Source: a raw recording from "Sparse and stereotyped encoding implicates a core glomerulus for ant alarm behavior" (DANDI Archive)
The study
The authors image odour-evoked calcium signals in the antennal lobe, the brain's first smell centre, of living clonal raider ants (Ooceraea biroi). They ask how alarm pheromones are represented across glomeruli and how alike this is between individuals. Ants received alarm pheromones, general odorants or paraffin oil (negative control).

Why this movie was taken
It is one trial of the unilateral alarm pheromone series, not chosen for what it shows. A worker 97-104 days into adulthood (ObirOrco-QF2, 15xQUAS-GCaMP6s, ie1-DsRed) receives 3% 4-methyl-3-heptanol from 2.3 to 7.3 s. GCaMP6s in olfactory sensory neuron axons brightens as calcium rises. Right antennal lobe; nominally up is lateral and right anterior, but the picture may be rotated or mirrored. Left: fluorescence, dim planes brightened. Right: largest dF/F among planes against the first two volumes, black 0% or less to white +186%; falls are not shown. Maximum projection of 8 of 33 planes, 15 µm apart, 35-140 µm deep, so depth is lost. 40 volumes, about 1.2 s apart, 0 to 47.18 s; 0.385 µm per pixel. Sideways shifts were corrected per plane, depth drift and bleaching were not; movement can cause speckle, patches or bright edges at right.

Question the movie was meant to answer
Does fluorescence in the antennal lobe change around the odour pulse, and if so where, when and for how long, as distinct from movement or drift?

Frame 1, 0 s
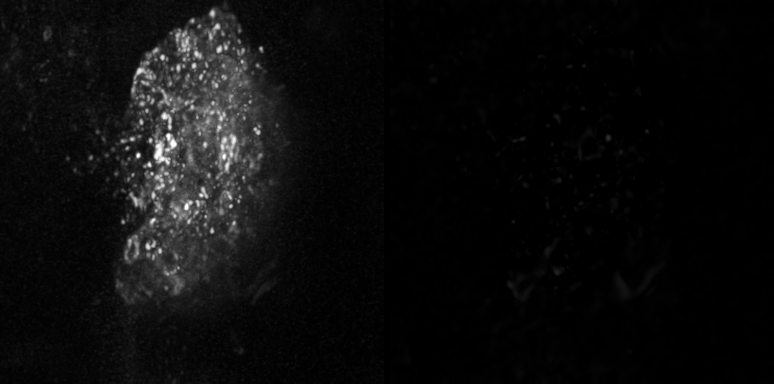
The antennal lobe is at rest, about two seconds before the pheromone arrives. It is the first relay for smell: olfactory sensory neurons in the antenna send their axons here and sort them by receptor type into glomeruli, where they synapse onto projection neurons and local interneurons. Clonal raider ants have roughly 500 glomeruli, in line with their large odorant receptor family. Orco, the shared co-receptor, drives GCaMP6s here, so the signal reports calcium in sensory axons, not in their targets. When an odorant opens receptor channels in the antenna, spikes should reach the terminals, admit calcium and brighten the glomeruli those neurons supply. The trial asks which glomeruli 4-methyl-3-heptanol, an alarm pheromone of this species, recruits, and for how long.

Resting GCaMP6s already outlines the lobe as a dense neuropil. The many bright puncta and small rings are probably axon swellings, bundles or glomerular rims, but projecting several depths together blurs glomerular borders. Bright resting spots reflect indicator amount as well as calcium, so they do not by themselves mean activity. The dF/F map is almost black, with only faint specks and thin edges; because this volume is part of the baseline, that is expected and shows the noise and slight movement any odour response must exceed.

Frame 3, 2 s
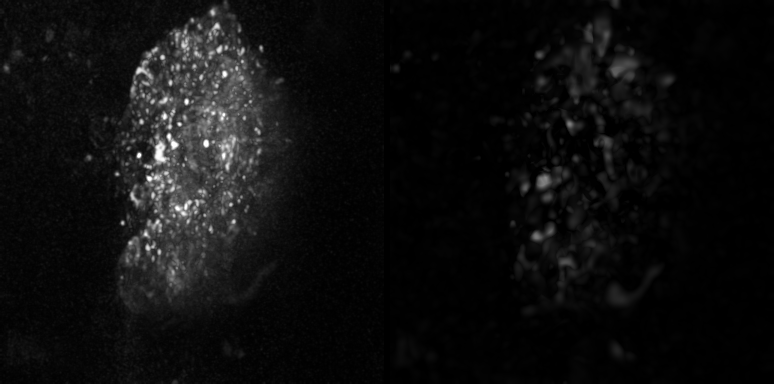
The brain has probably shifted in depth just as the pheromone pulse begins, so this is not yet clear evidence of an odour response. The axons were steady through the second volume. In this one, which by volume count starts about 0.1 s after odour onset, dF/F rises abruptly in scattered patches across the lobe. At the same time the resting anatomy itself changes: puncta beside the nominally posterior edge largely vanish, small rings and swellings are replaced by others, and a curved strand outside the main neuropil stands out more clearly and also appears in dF/F. Calcium entry should brighten axons in place; it should not swap one set of structures for another.

The ant may have twitched, perhaps startled by the switch in airflow, or its brain may have moved spontaneously. Calcium entry driven by the odour is unlikely this early. In other trials of this study, in this ant and in two others, compact territories first brighten about 5 to 8 s into the recording, probably because the odour needs seconds to reach the antenna and GCaMP6s to rise. The compact patches toward the posterior side are therefore more likely displaced tissue than first responders.

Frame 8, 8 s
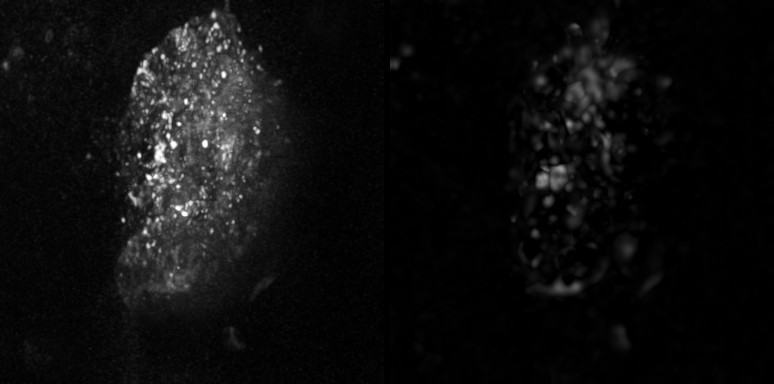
Sensory axons in the lateral neuropil probably begin to respond at 7 to 8 s, as the pulse ends. In one patch a short curved process, about 5 µm long, starts to brighten in the resting picture at 6 to 7 s and is clearly brighter at 8 s, while the puncta around it keep their places; part of the patch nearly triples its dF/F between 7 and 8 s. Calcium entering a few axons would light them up in place like this, and the delay matches other trials of this study, where clear responses start about 5 to 8 s into the recording. A fibre drifting into the sampled depth is less likely, because the brain is at its steadiest between these volumes.

Two adjoining patches toward the posterior side, one about 5 by 7 µm and the other about 8 by 11 µm, are weaker evidence. They rise at 2 to 4 s, in step with the brain's shift and before other trials respond, and spots well outside the lobe rise with them. The pair and those spots fall together at 5 s and return one volume later, as tissue leaving and re-entering the sampled depth would. The pair keeps its outline at 6 to 8 s, but so does the anatomy around it.

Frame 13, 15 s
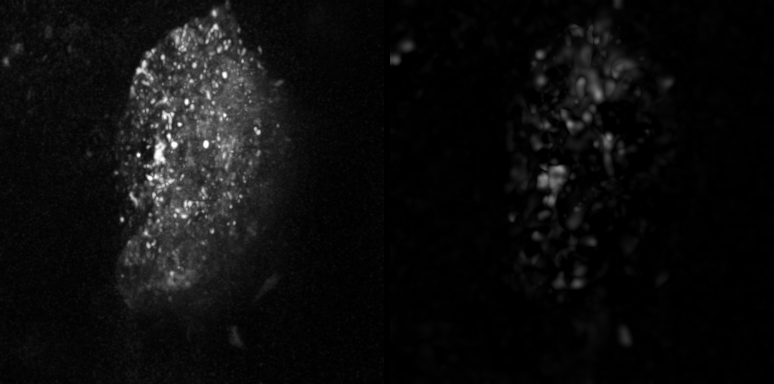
The lateral axons probably carry their calcium rise past the pulse and are only beginning to let it go. The curved process is brightest at 11 to 12 s, about four seconds after the nominal odour offset, then dims by roughly a fifth, and the posterior part of its patch loses about a third of its dF/F by 15 s. Such slowness is plausible: in a trial of this ant with a related alcohol, responding glomeruli peak at about 10 s and take some twelve seconds more to halve, probably through lingering odour, prolonged firing and indicator decay. The medial lobe shifts at 11 to 12 s, so movement may add to the peak, but the rise began before that.

The posterior pair behaves differently. As the larger territory brightens at 11 to 12 s, its smaller neighbour dims to about a third and medial structures rearrange; at 13 s the larger one drops by half, the neighbour returns and the medial pattern fades. Tissue moving through the sampled depths explains these opposite, abrupt changes better than calcium reversing in adjacent axons, so the larger territory's raised signal at 15 s is not good evidence of firing.

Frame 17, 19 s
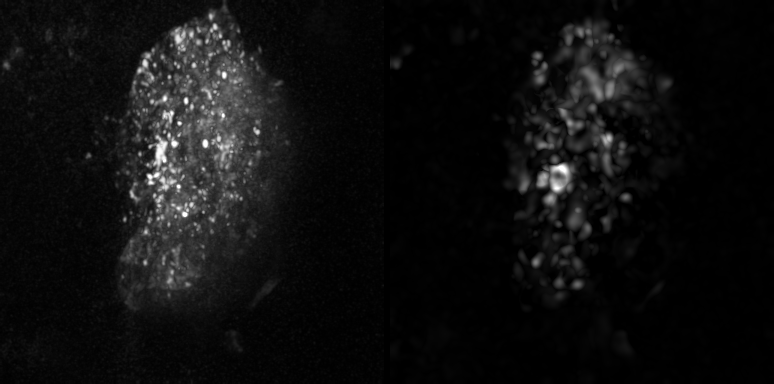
The brain probably moves again at 18 to 19 s, and the posterior pair jumps with it. The larger territory weakens by 17 s, partly recovers at 18 s, then brightens abruptly at 19 s into a ring with a darker core, about 12 s after the odour ended. Across the rest of the lobe mean dF/F doubles between 17 and 19 s, scattered patches strengthen, the small spots outside the lobe brighten, and the puncta around the pair are partly replaced. In honeybees, many sensory axons end in a glomerulus's outer shell (PMC4148592), so a ring could be terminals around one glomerulus; but its core is no brighter than at 12 s and only the rim has gained, as when a bright edge moves into view. A delayed burst of firing cannot be excluded but needs no invoking.

The lateral response does not follow this jump closely. The curved process there stays bright in the resting picture, below its 12 s peak, and the posterior part of its patch is still about a third down, while neighbouring lateral structures gain with the movement. Calcium lingering in a few lateral axons fits that better than a depth shift alone.

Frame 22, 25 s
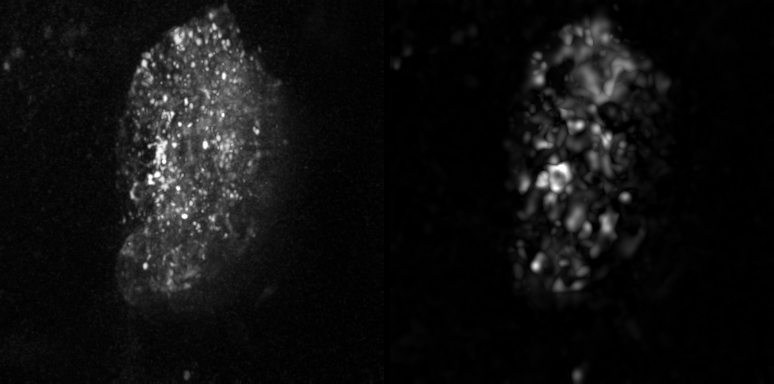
The larger posterior territory does not return to rest. Its ring keeps the same outline through 25 s, about 18 s after the odour ended, and the smaller neighbour stays bright beside it. Odour responses in this ant can outlast the pulse by more than ten seconds, but they then decline; a plateau without decline is better explained by a brain resting at a different depth from baseline.

The short-term changes also point to movement. The ring dims at 22 and 23 s, while a medial patch on the anterior side strengthens, the strand outside the lobe changes shape and fades, and a separate spot appears beyond the medial edge. At 24 s, these largely reverse. Tissue outside the lobe should not follow odour-driven firing, so the brain is probably moving between positions. At 25 s the strand fades and the spot returns, yet the ring stays bright, so this swing is not what holds it up; a longer-lasting offset could be.

The lateral cluster is splitting in two. Its posterior part has sunk to about 40% of its peak dF/F and the curved process is slowly dimming, as a waning response would. Its anterior part has instead grown since 19 s, along with the rest of the lobe, and is probably displaced tissue.

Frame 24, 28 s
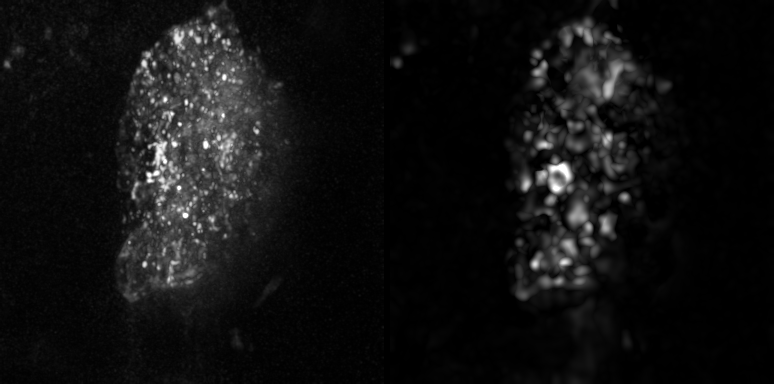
The antennal lobe has probably shifted in depth again, most clearly in its medial part, while the posterior ring hardly changes. At 27 s, small medial patches regroup and the separate spot beyond the lobe gives way to others. By 28 s, the medial border and its posterior corner light up as a continuous edge in dF/F and the outside strand becomes clearer. Odour-driven calcium should fill glomeruli, not trace the lobe's boundary, so these gains are better read as new tissue entering the sampled depths than as recruited axons.

The ring keeps its dark core and outline about 21 s after odour offset, but its smaller neighbour dims at 28 s, much as it did at 11 to 12 s. Adjacent territories shifting separately could mean different calcium clearance, but the simultaneous medial rearrangement favours movement. The ring's stability suits a lasting depth offset or sustained calcium; with no decay yet, these cannot be separated.

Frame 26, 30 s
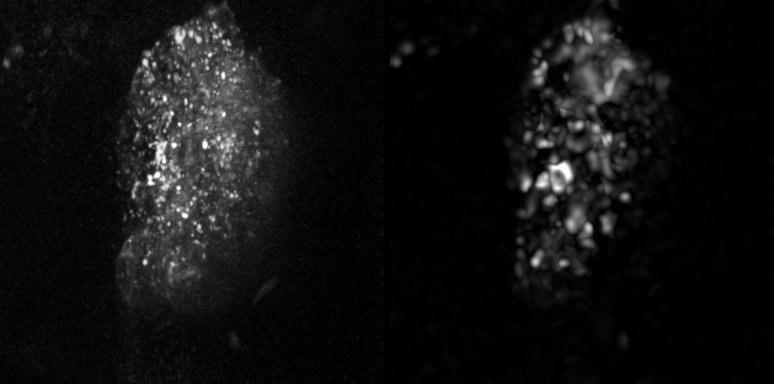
The medial antennal lobe has returned towards its earlier depth, which supports reading the bright edge at 28 s as tissue moving into view. The medial border and posterior corner lose most of their dF/F within one volume and stay dim at 30 s, while the spot beyond the lobe returns. Calcium in firing axons would not be expected to appear and vanish along the lobe's boundary in step with a structure outside it.

The smaller posterior neighbour recovers as the medial edge fades, and is still bright at 30 s. This repeats its opposite swing at 11 to 13 s, so its dips are probably changes in which part of the glomerulus is sampled, not pauses in calcium entry.

The larger territory keeps its ring and dark core about 23 s after the odour ended, with no sign of decay, which a lasting depth offset explains more simply than continued firing. The lateral process does decay: it stands out by only about 60% of its excess at 12 s, although the cluster around it is still raised. That slow fall, across volumes in which the medial lobe swung out and back, fits calcium clearing from a few lateral axons.

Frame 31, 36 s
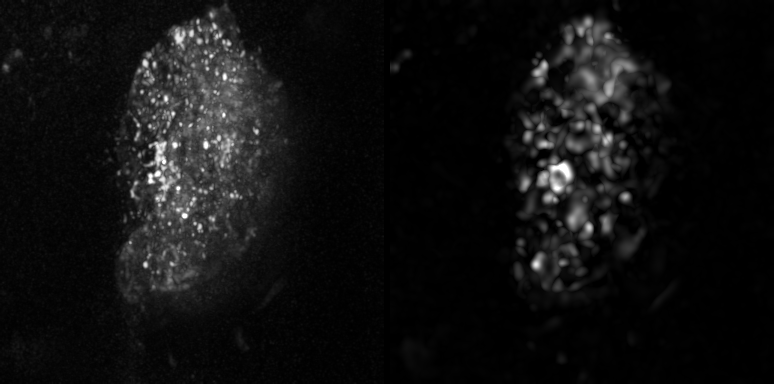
The medial antennal lobe is now swinging back and forth in depth, while the larger posterior territory barely changes. The medial border and its anterior side gain dF/F at 34 s, lose most of it at 35 s and regain it at 36 s. Each time, fine strands appear in the resting neuropil there, and the spot beyond the lobe weakens as another structure appears farther out. Such paired reversals fit tissue entering and leaving the sampled depths, not axons being recruited. The cause is unseen; haemolymph pumping or muscle contractions are possible, and sampling every 1.2 s could disguise a faster rhythm.

The smaller posterior neighbour drifts down from 34 to 36 s without following these swings, so they are largely a medial affair. The ring keeps its dark core and near-constant brightness about 29 s after odour offset. The repeated swings therefore do not generate the ring's signal, but its lack of decay still favours a lasting offset over a transient odour response. The lateral cluster persists as a patch, yet the curved process within it stands out only about a third as much as at its 12 s peak, so the calcium rise there is nearly over.

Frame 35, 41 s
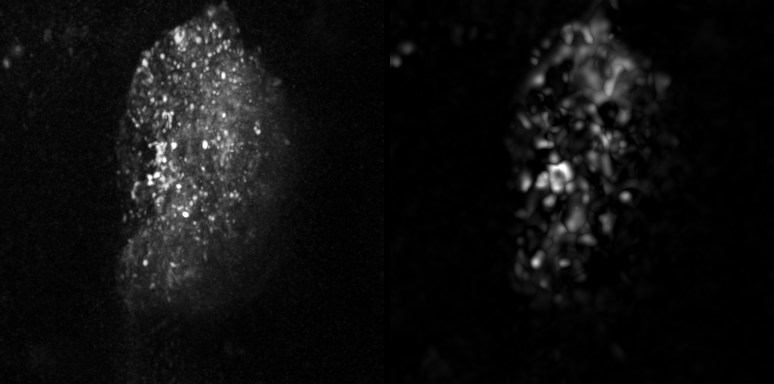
The antennal lobe makes another probable depth shift at 41 s, after a calmer stretch, and the larger posterior territory still does not return to rest. The medial border's anterior patch is gone by 38 s, and most of the lobe then holds a similar pattern to 40 s. At 41 s many small central patches dim together, the medial neuropil loses its fine strands and the outside strand nearly vanishes, while a soft edge appears along the posterolateral border. Axons silenced by falling calcium should keep their anatomy, so displacement explains this better than a response ending.

The ring keeps its dark core about 34 s after odour offset, dimming only modestly at 39 and 41 s. Its smaller neighbour and the lateral cluster also persist. Small spots well outside the lobe, beyond its posterolateral side, likewise stay raised in dF/F, so a lasting change from baseline need not involve odour-driven firing. Sustained calcium in the ring remains possible, but its late persistence cannot give a response duration.

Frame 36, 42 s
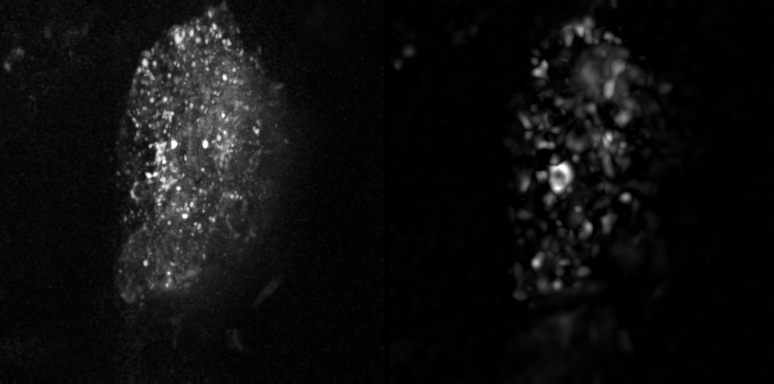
The antennal lobe keeps moving at 42 s rather than simply undoing its 41 s displacement. Some changes reverse: the soft posterolateral edge disappears from dF/F, the medial border sharpens and the strand outside the lobe returns with a second structure beyond the medial side. Yet mean dF/F across the lobe falls by about another fifth, a diffuse glow appears beyond the medial border, and the resting anatomy resembles that of 40 s no more closely than the 41 s volume does. Axon calcium cannot explain linked changes inside and outside the neuropil, whereas tissue moving through the sampled depths, perhaps tilting as it goes, can.

The larger posterior territory keeps its ring and dark core about 35 s after odour offset, while its smaller neighbour shrinks to less than a quarter of its dF/F, as in earlier shifts. The ring is therefore less sensitive to this particular movement, perhaps because it extends farther in depth, but that does not make it active. The lateral cluster softens yet remains. With no recovery to baseline, a lasting offset is still the simpler explanation, and sustained calcium in the ring remains unproven.

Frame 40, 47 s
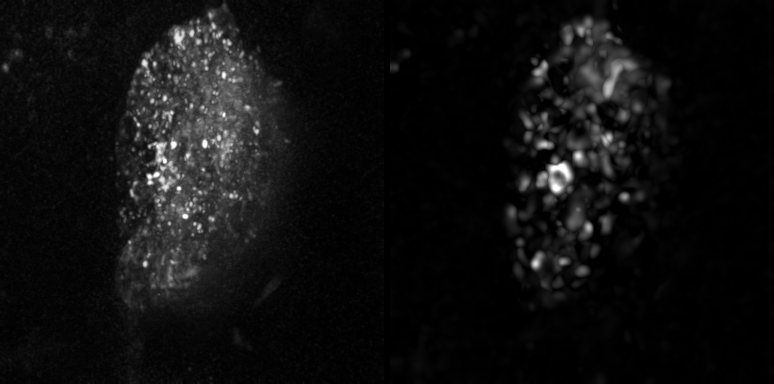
The recording ends with the larger posterior territory still raised, about 40 s after the pheromone stopped, and that signal is probably mostly displacement. At 44 s the resting anatomy comes closer to its baseline appearance than at any time since 18 s, and the ring, the lateral cluster and most scattered patches all dim together; by 46 to 47 s the brain has moved away again and they recover. The diffuse glow beyond the medial border disappears and a structure there flares briefly. Across the trial, dF/F over the lobe rises and falls with how far the anatomy departs from baseline, as does the ring, so the ring is a poor measure of calcium.

A compact patch beside the ring brightens at 45 s and stays. Spontaneous firing in a few axons is possible, but tissue entering the sampled depth is likelier.

The lateral process is the best candidate for a pheromone response. At 44 s its surroundings look much as they did at 15 s, when it was bright, yet it is now barely visible; movement alone would have brought it back. It rose from about 6 s, peaked at 11 to 12 s and faded over roughly 30 s. It did not reappear in a repeat trial of this ant, which also moved, so odour drive remains tentative.

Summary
Olfactory sensory axons carry odour signals from the antenna into glomeruli, where spikes admit calcium that GCaMP6s reports. The lobe was at rest at 0 s. From about 2.4 s dF/F rose in scattered patches, but the resting anatomy changed too, so the brain probably shifted in depth before odour could have driven a response. From about 6 to 7 s, during the steadiest volumes, a short curved process in the lateral neuropil brightened while the puncta around it stayed in place. It peaked at 11 to 12 s and faded over roughly 30 s, which fits calcium entering and slowly leaving a few axons.

Most other dF/F is displacement. Two posterior territories rose at 2 to 4 s with the shift; the larger jumped to a bright ring at 19 s and stayed raised to 47 s. Over the trial, dF/F across the lobe and in the ring follows how far the anatomy has moved from baseline. The resting puncta at 28, 36 and 47 s resemble one another closely, those at 15 s are intermediate, and the brain never regained its starting position.

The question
Partly. The best candidate response is lateral: the curved process and the patch around it, rising from about 6 to 8 s, peaking at 11 to 12 s, and nearly gone by 36 to 44 s. When the brain moved partway back at 44 s, its surroundings looked much as at 15 s but the process stayed dark, so movement alone does not explain it. The timing fits other trials of this study, where clear responses begin at about 5 to 8 s and can last tens of seconds. Sparse responses are usual: in younger ants, only a few of about 500 glomeruli respond to alarm pheromones (PMC11265976). However, the process did not light up in a repeat trial of this ant with the same odour, which also moved, so spontaneous activity remains possible. The posterior pair began too early and follows movement. The medial edge at 28 s and the reversals at 34–36 s are movement, as is the lobe-wide dimming at 41–44 s.

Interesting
1. The lateral response is a thin process rather than a filled glomerulus. It may be an axon branch, with most of its glomerulus between the sampled planes. I am fairly confident that it brightened in place, less so that the pheromone caused it. All 33 planes and repeated pheromone and paraffin oil pulses would test this.

2. The brain moves as the valve switches, and another ant given the same odour shows a similar jump in the same volume. Airflow or a startle could do this, or coincidence. Confidence is low. Filming antennae and legs during pheromone and paraffin oil pulses would separate these.

3. The medial lobe reverses position between volumes at 34–36 s, while the ring barely changes. Haemolymph pumping or muscle contraction could pull on one side of the brain. I am fairly confident of movement, but its cause is a guess. Fast single-plane imaging with a heartbeat or muscle recording would test it.

